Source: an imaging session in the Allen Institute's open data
# One familiar picture lets VIP interneurons escape suppression

A mouse sits still while eight photographs it knows well flash on a screen. During seven of them, the VIP interneurons of its visual cortex stay nearly quiet. During the eighth they become more active over the first few flashes, in two cortical areas at once, while the animal's wheel and pupil show nothing unusual. Of 83 cells, 73 are most active during that same picture. In the primary visual area, 54 of 56 are.

VIP cells are usually described as messengers of running and arousal. They are that here too. But this mouse rested for most of the session, and at rest the cells depended strongly on what had been on the screen in the last few seconds. The session suggests a population held down by vision, to a degree that differs between pictures, and slow to recover when the hold is loosened.

## The cells and the experiment

VIP cells are inhibitory neurons, named after the vasoactive intestinal peptide they make. They mainly inhibit somatostatin (SST) interneurons, which in turn inhibit pyramidal cells. Active VIP cells can therefore loosen the inhibition on the cortex's output neurons. SST cells inhibit VIP cells in return, so the two classes compete. Earlier work found that high-contrast gratings suppress VIP cells and that weak ones can excite them (Millman et al., 2020, eLife). In the task used here, familiar pictures suppress VIP cells, and leaving out an expected picture produces a ramp of activity (Garrett et al., 2020, eLife).

The animal was a six-month-old male whose VIP cells carried the calcium indicator GCaMP6f. It had been trained to lick for water when a flashed picture changed, and had seen these pictures in 47 earlier sessions. This was its first session of passive viewing with this set, with the spout withdrawn. Each picture appeared for a quarter of a second, every three quarters of a second, in a series of typically twelve flashes before another took over. An hour held 351 changes and 192 omitted flashes. Five minutes of grey screen came before and after, and a repeated film ended the session.

The microscope followed 56 cells in primary visual cortex (V1), at depths of 75, 150 and 223 µm, and 27 cells in the neighbouring lateromedial area (LM), at 142, 229 and 304 µm. Activity is given as the percentage rise in fluorescence (ΔF/F) above a cell's usual resting level during visual stimulation. Zero means that quiet level, which need not be an absence of spikes. The mouse was at rest, several seconds from any turn of the wheel, for 72% of the hour and ran for 17%. Pictures are called by their catalogue numbers.

## Pictures hold the cells down, and release takes seconds

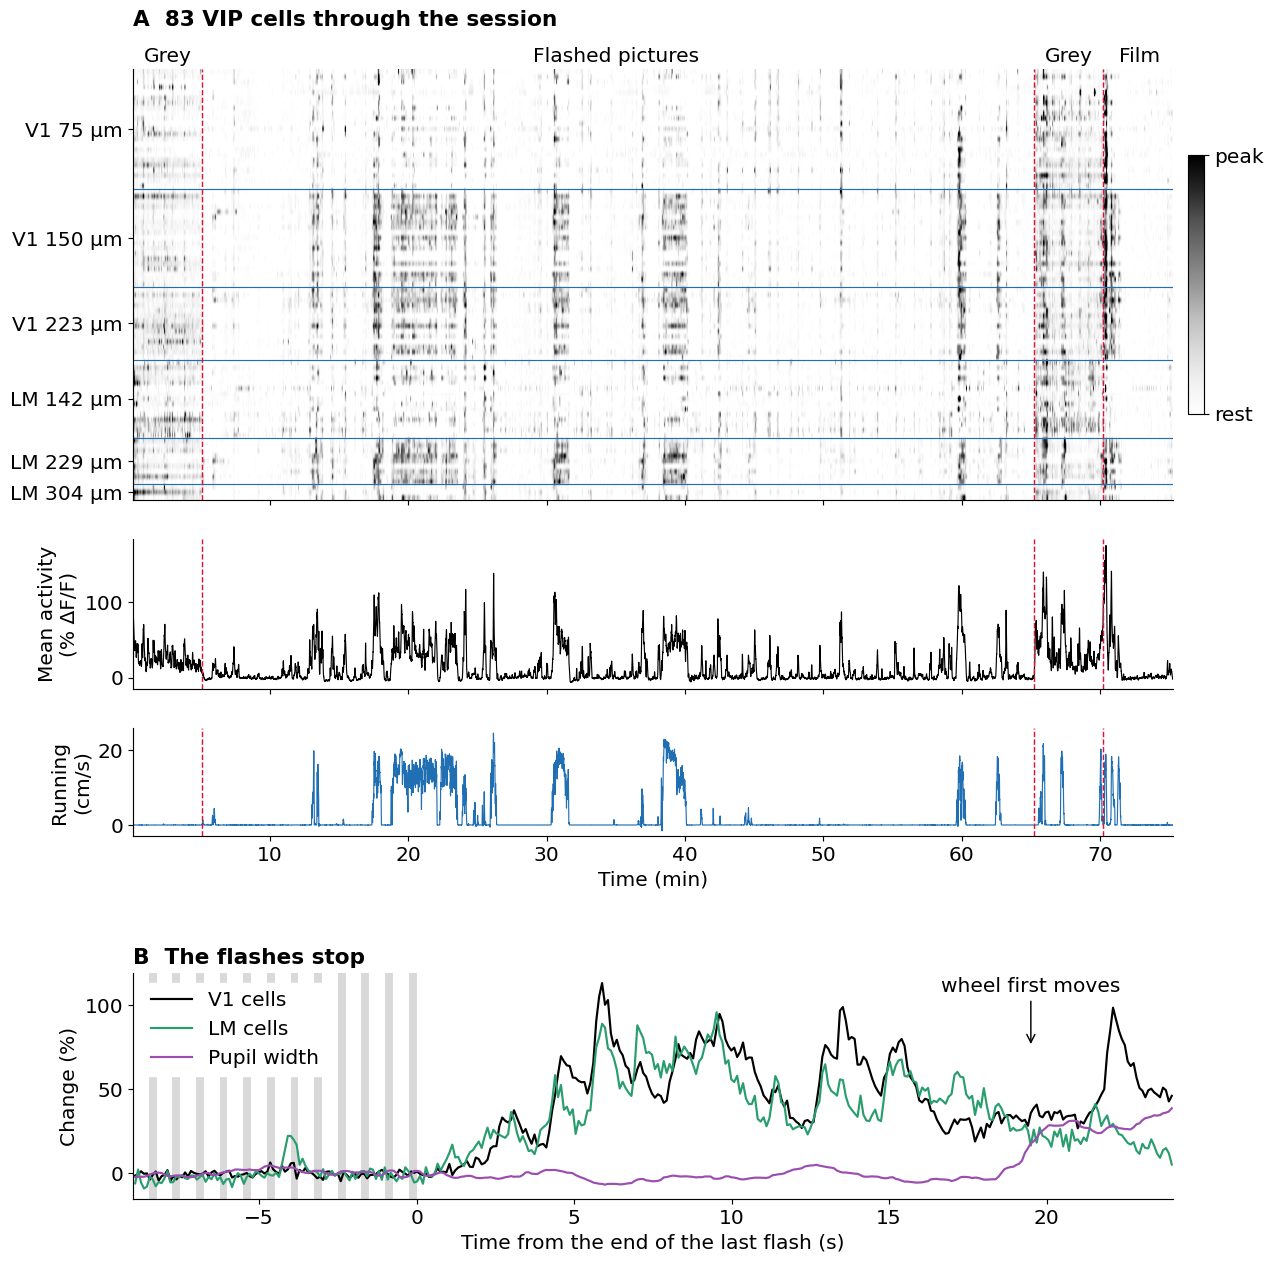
In the resting mouse, VIP cells were far more active in front of a blank screen than in front of pictures (panel A). They averaged 23% in the opening grey period and 26% in the closing one, against 4% during the flashes and 1% during the film. The large burst as the film began came amid bouts of running, with a wide pupil, and did not recur on later repeats at rest. Of the 83 cells, 74 were more active in both grey periods than during the flashes. Arousal does not account for this: the pupil was narrower in the first grey period than during the flashes, and the same width in the second. A screen that was grey two thirds of the time was enough to keep the cells down.

When the flashes ended, the cells came back slowly (panel B). The population stood at 5% just over a second after the last picture, averaged 22% between two and four seconds, and peaked at 105% at 5.9 seconds. V1 and LM surged together, and 77 cells rose by more than five percentage points. The pupil barely changed during the surge, and the wheel did not move until 19.5 seconds had passed. The peak was several times the average grey-screen level, but it need not be a rebound, since the resting cells produced bursts of 86% to 117% later in the same grey period.

This ending happened only once, and the last picture was the most suppressive of the eight. Still, it suggests that flashed pictures leave an after-effect much longer than the half-second gap between them. The likely source of the suppression is visually driven inhibition from SST cells, which were not recorded. Slow recovery could reflect lingering inhibition, or excitation that has adapted and needs time to return.

## One picture is the exception for almost every cell

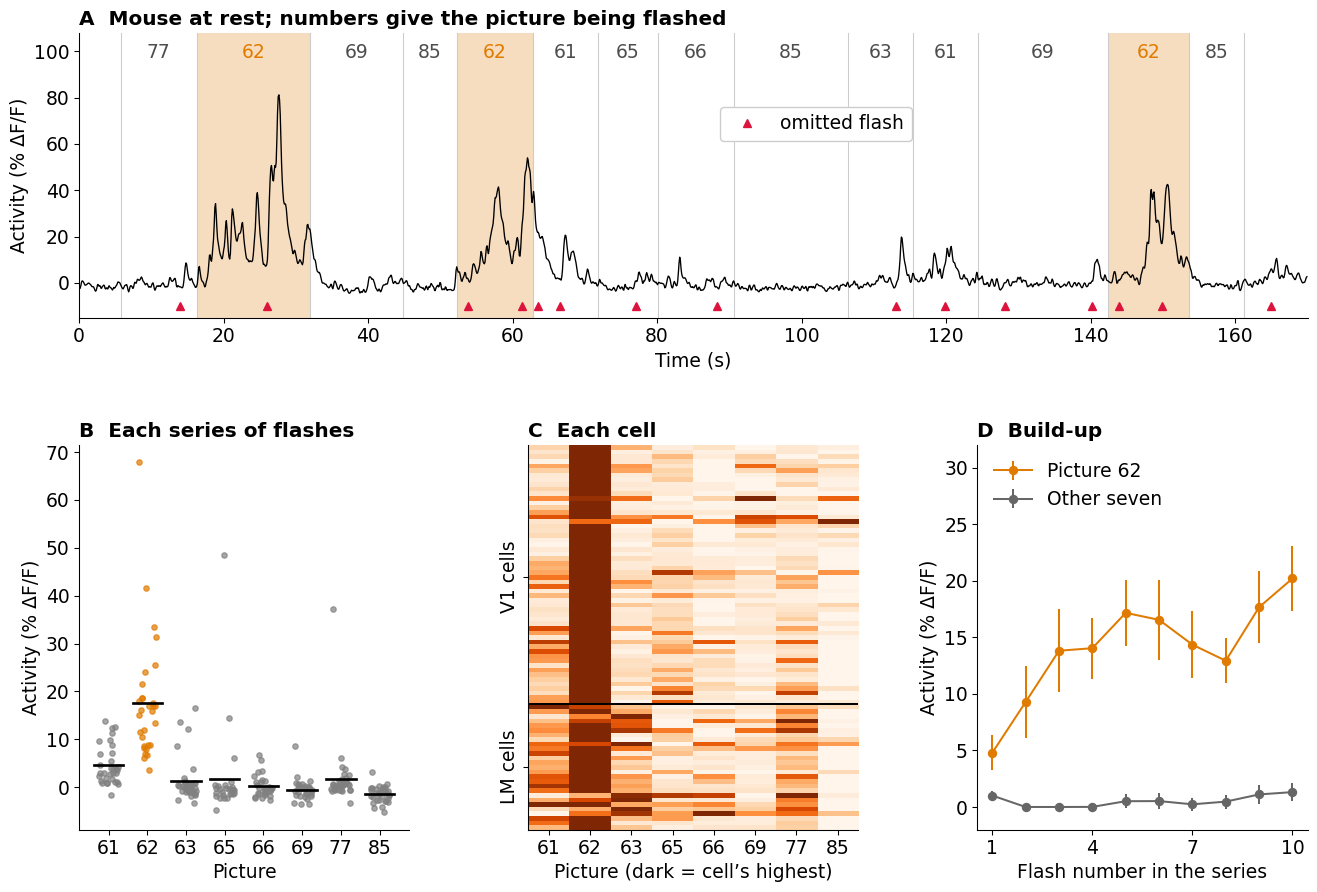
Picture 62 did not keep the cells quiet (panels A and B). In the gaps between its flashes, with omissions set aside, the resting population averaged 17.7%, and the median cell 8%. The other seven pictures averaged 1.1%, ranging from −1.5% for picture 85 to 4.7% for picture 61. The evidence comes from 30 separate series of picture 62 and 224 series of the others. A randomly chosen series of picture 62 beat a randomly chosen other series 97% of the time, and none of 10,000 shuffles of the picture labels gave any picture so high a mean.

The preference was almost unanimous (panel C). It held for 54 of 56 V1 cells and 19 of 27 LM cells, and 64 cells ranked picture 62 first in each half of the hour separately. Every imaged depth showed it. In V1 at 75 µm, picture 62 gave 20% and the rest together gave 0.1%. LM was less exclusive, with picture 61 reaching half the level of picture 62.

The mouse gave no sign of finding this picture special. Mean pupil width differed by less than 1% between it and the others, and neither gaze nor brain movement differed detectably. The signal belonged to the cell bodies: the surrounding tissue brightened by only about 1%, and 69 cells kept the preference when that background was subtracted in full.

Such agreement suggests that these cells share an input that outweighs their individual tuning. My guess is that picture 62 is low in contrast, or otherwise poor at driving SST cells, in the part of the visual field that these patches of cortex serve. That would fit the known preference of VIP cells for weak stimuli. The pictures themselves were not available to check. On this account, a patch of cortex serving another part of the screen could favour another picture.

## The escape builds with repetition

Repetition usually weakens a sensory response. Here it did the opposite (panel D above). Activity was 5% after the first flash of picture 62, 14% after the third and 17% after the fifth, three seconds into the series. Later flashes exceeded the first in 21 of 23 uninterrupted series. Calcium lingers and can add up across flashes, but the estimated firing also grew, three- to fourfold. The escape was present from the first minutes to the last, with no dependable trend over the hour.

Picture 62 was not simply invisible to the circuit. In V1, each flash first pushed activity down, most steeply at about 0.1 seconds. The cells then turned upward at about 0.2 seconds, around the time the picture disappeared, and gained about three points by 0.35 seconds. No other picture produced this late rise at rest, so picture 62 may excite the V1 cells as well as suppress them less. LM cells reached their raised level with little net gain in that interval.

A change of picture, the event that had earned this mouse its water, did almost nothing in itself. Across 179 changes at rest among the other seven pictures, the response differed from that to a repeated flash by −0.3 points, and only one cell responded detectably. During running there was a hint of a change response, about four points, which fell short of significance.

Other work offers a mechanism for the build-up. During a ten-second stimulus, VIP cells in V1 grow more active while most SST cells fade (Heintz et al., 2022, Nature Communications). If picture 62 recruits only marginal inhibition, a little fading could let VIP cells begin to fire and then suppress their own inhibitors. A simpler possibility is that the after-effect of the previous picture takes a few seconds to wear off. The build-up and the recovery at the end of the hour have similar time courses, and this session cannot separate the two explanations.

## The omission ramp depends on the picture that came before

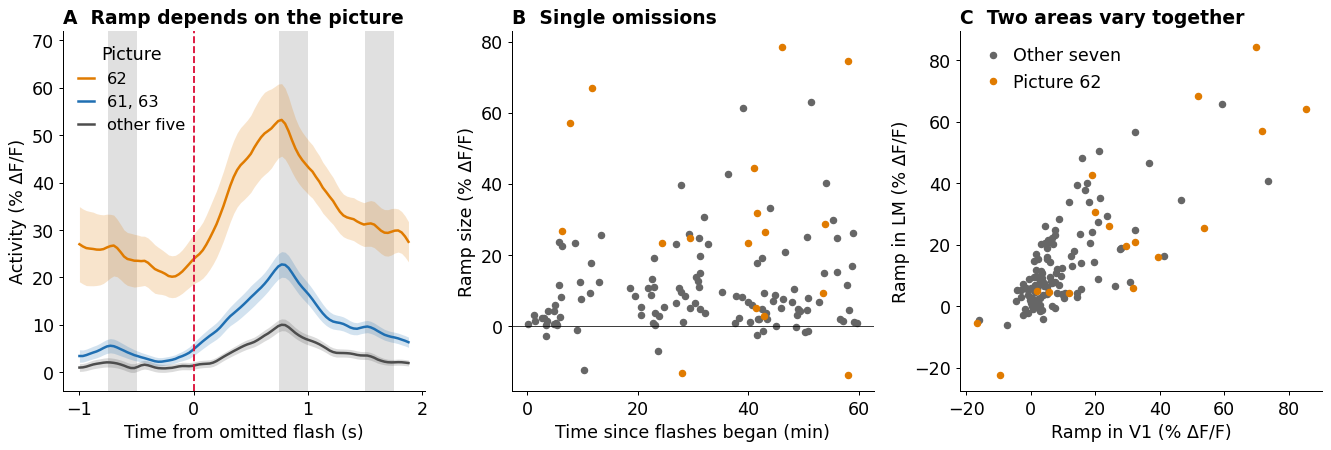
The familiar omission ramp was present without any task. Across 133 omissions at rest, 71 of 83 cells rose significantly and none fell. Between the moment the flash was due and the arrival of the next one, V1 cells gained 12 points on average and LM cells 15. The next picture cut the ramp off.

The screen is the same grey in every omission, yet the ramp's size depended on which picture was being repeated (panel A, where grey bars mark flashes). It was 29 points with picture 62, 17 and 15 with pictures 61 and 63, and 3 to 10 with the other five. The pictures still differed when picture 62 was left out (p = 0.003). The cells that favoured picture 62 most were also those with the largest ramps after other pictures (rank correlation 0.73, or 0.49 among cells of comparable overall responsiveness).

The ramp was also unreliable (panel B). Only 55% of omissions produced a rise beyond the usual fluctuation between flashes, and the largest fifth supplied 59% of the total. V1 and LM tended to succeed or fail together (panel C), with a correlation of 0.62 after allowing for picture identity, much as they fluctuated together during ordinary flashes. A wider pupil beforehand predicted a larger ramp only weakly (rank correlation about 0.2). Something shared by the two areas, and barely evident in the pupil, seems to set how readily the cells rise.

Ramps did not wear out over the hour. If anything they were missing at first: the 11 omissions of the first five minutes averaged 1.6 points, against 7.9 for later omissions of the same pictures. I noticed this only after seeing the data, so it needs confirming.

A pure alarm for a missed event should be much the same whichever picture is missing. These ramps look more like recovery from the last flash, allowed to run on. Electrical recordings in the same task led to a similar view: visual cortical firing ramps straight through the time of the omitted picture (Nitzan and Buzsáki, 2025, Science Advances). In keeping with this, the two pictures that left activity highest between flashes, 62 and 61, gave the largest ramps. The match was loose beyond those two (rank correlation 0.52 across the eight, not significant). Pictures 63 and 65 held the cells about equally low, yet the ramp after 63 was about four times larger. Depth of suppression and speed of recovery may be partly separate properties, and some contribution from expectation remains possible.

## Running favours the deeper cells

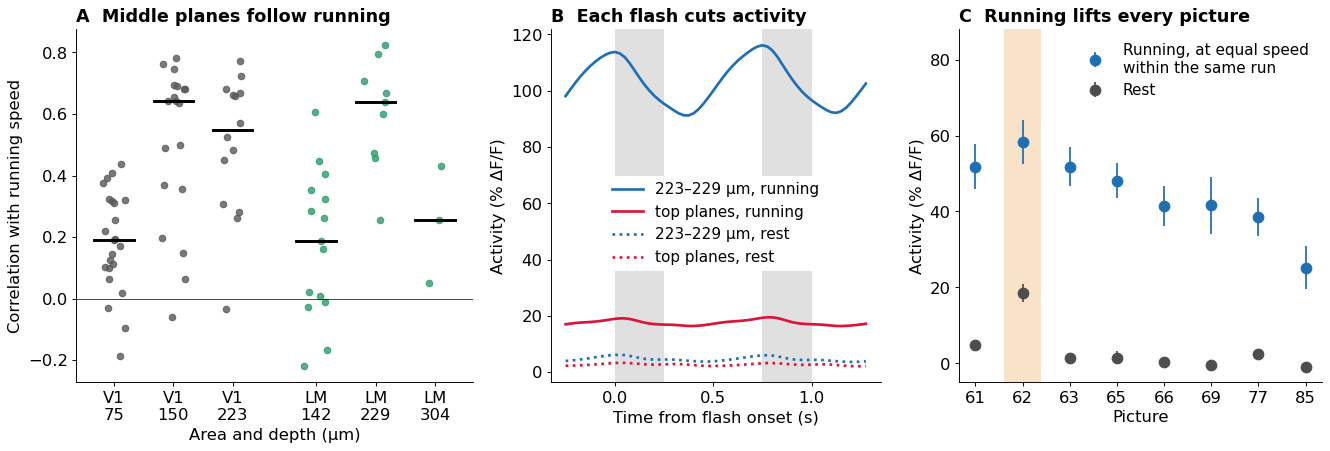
Running raised activity in 66 cells and lowered it in 8. The effect was very uneven. The mean gain was 43 points but the median only 17, and ten cells supplied 57% of the total.

Depth sorted the cells (panel A). In V1, the median correlation with running speed was 0.17 at 75 µm, against 0.63 at 150 µm and 0.53 at 223 µm. In LM it was 0.18 at 142 µm and 0.63 at 229 µm. The top plane of each area was less active than the next one or two planes down in all 11 sustained runs of the hour. The upper cells were not merely harder to see, because their signal quality was similar and they responded as well as the others to a grey screen. For 26 of the 38 cells in the top planes, removing the pictures did more than running did. For 35 of the 42 cells in the three middle planes, running did more.

A few cells went the other way altogether. One upper LM cell ramped by 85 points during omissions at rest. Running lowered its activity by 20 points and shrank its ramp to 16. Most of the other decreases were only one to three points, small enough to come from movement of the brain.

A stronger link to running in deeper VIP cells has been reported in V1 (Dipoppa et al., 2018, Neuron). This session, with one field at each depth, agrees and suggests the same in LM, though depth in micrometres is not the whole rule. V1 at 150 µm and LM at 142 µm behaved quite differently, and the three deepest LM cells followed running only weakly. A plausible explanation is that VIP subtypes lie at different depths and differ in their sensitivity to signals that accompany movement, such as acetylcholine. Running always came with a wide pupil, so movement and arousal cannot be told apart here.

## Running lifts the cells but leaves the suppression

Running did not make the cells deaf to the flashes. At 223 to 229 µm, each flash pulled activity from about 115% to 91%, with the trough near 0.4 seconds, and the cells climbed back before the next (panel B above). At rest the same cells swung by less than three points, presumably because they had little activity to lose. Omission ramps persisted during running and averaged 15 points.

The running cells were active under every picture, so picture 62 no longer stood alone, but it seems to have kept its lead (panel C above). Its series fell in somewhat slower running than the rest. Compared at equal speed within the same run, it led the others by 16 points (95% interval 2 to 30), close to its 17 points at rest. Only ten series fell during running, so the estimate is loose, and without the allowance for speed and run the lead was 12 points and not significant. Pictures 61 and 63 came close behind. Only 18 cells still ranked picture 62 first, though the large fluctuations of running would hide most single-cell preferences anyway. The broad ordering of the pictures survived (rank correlation 0.71), with picture 85 lowest in both states.

The other seven pictures, packed within about six points at rest, spread from 25% to 52% during running. A threshold would explain this. At rest, seven pictures may keep the cells below firing threshold and one may not, turning a graded difference in inhibition into a nearly all-or-none difference in output. Running would lift the cells above threshold for every picture and expose the gradation. The eye also shifts during running and brings different parts of each picture onto these cells, which is a rival explanation that I cannot exclude.

## What this suggests about the circuit

In this one mouse, VIP cells rose in four situations: a blank screen, a missing flash, one particular picture, and running. The first three can be read as the same event, a weakening of visually driven suppression that unfolds over a few seconds, though the picture may add some excitation of its own. Running appears to act as a separate drive, strongest on the cells of the middle planes.

If these cells inhibit SST cells as they do in other experiments, then a resting animal's visual cortex is not equally inhibited for all familiar scenes. A few seconds of the right picture could loosen dendritic inhibition across patches of both V1 and LM with no outward sign. That consequence is an inference, because neither SST nor pyramidal cells were recorded. The clearest test would be to image SST cells at the same spot, where they should respond least to picture 62.

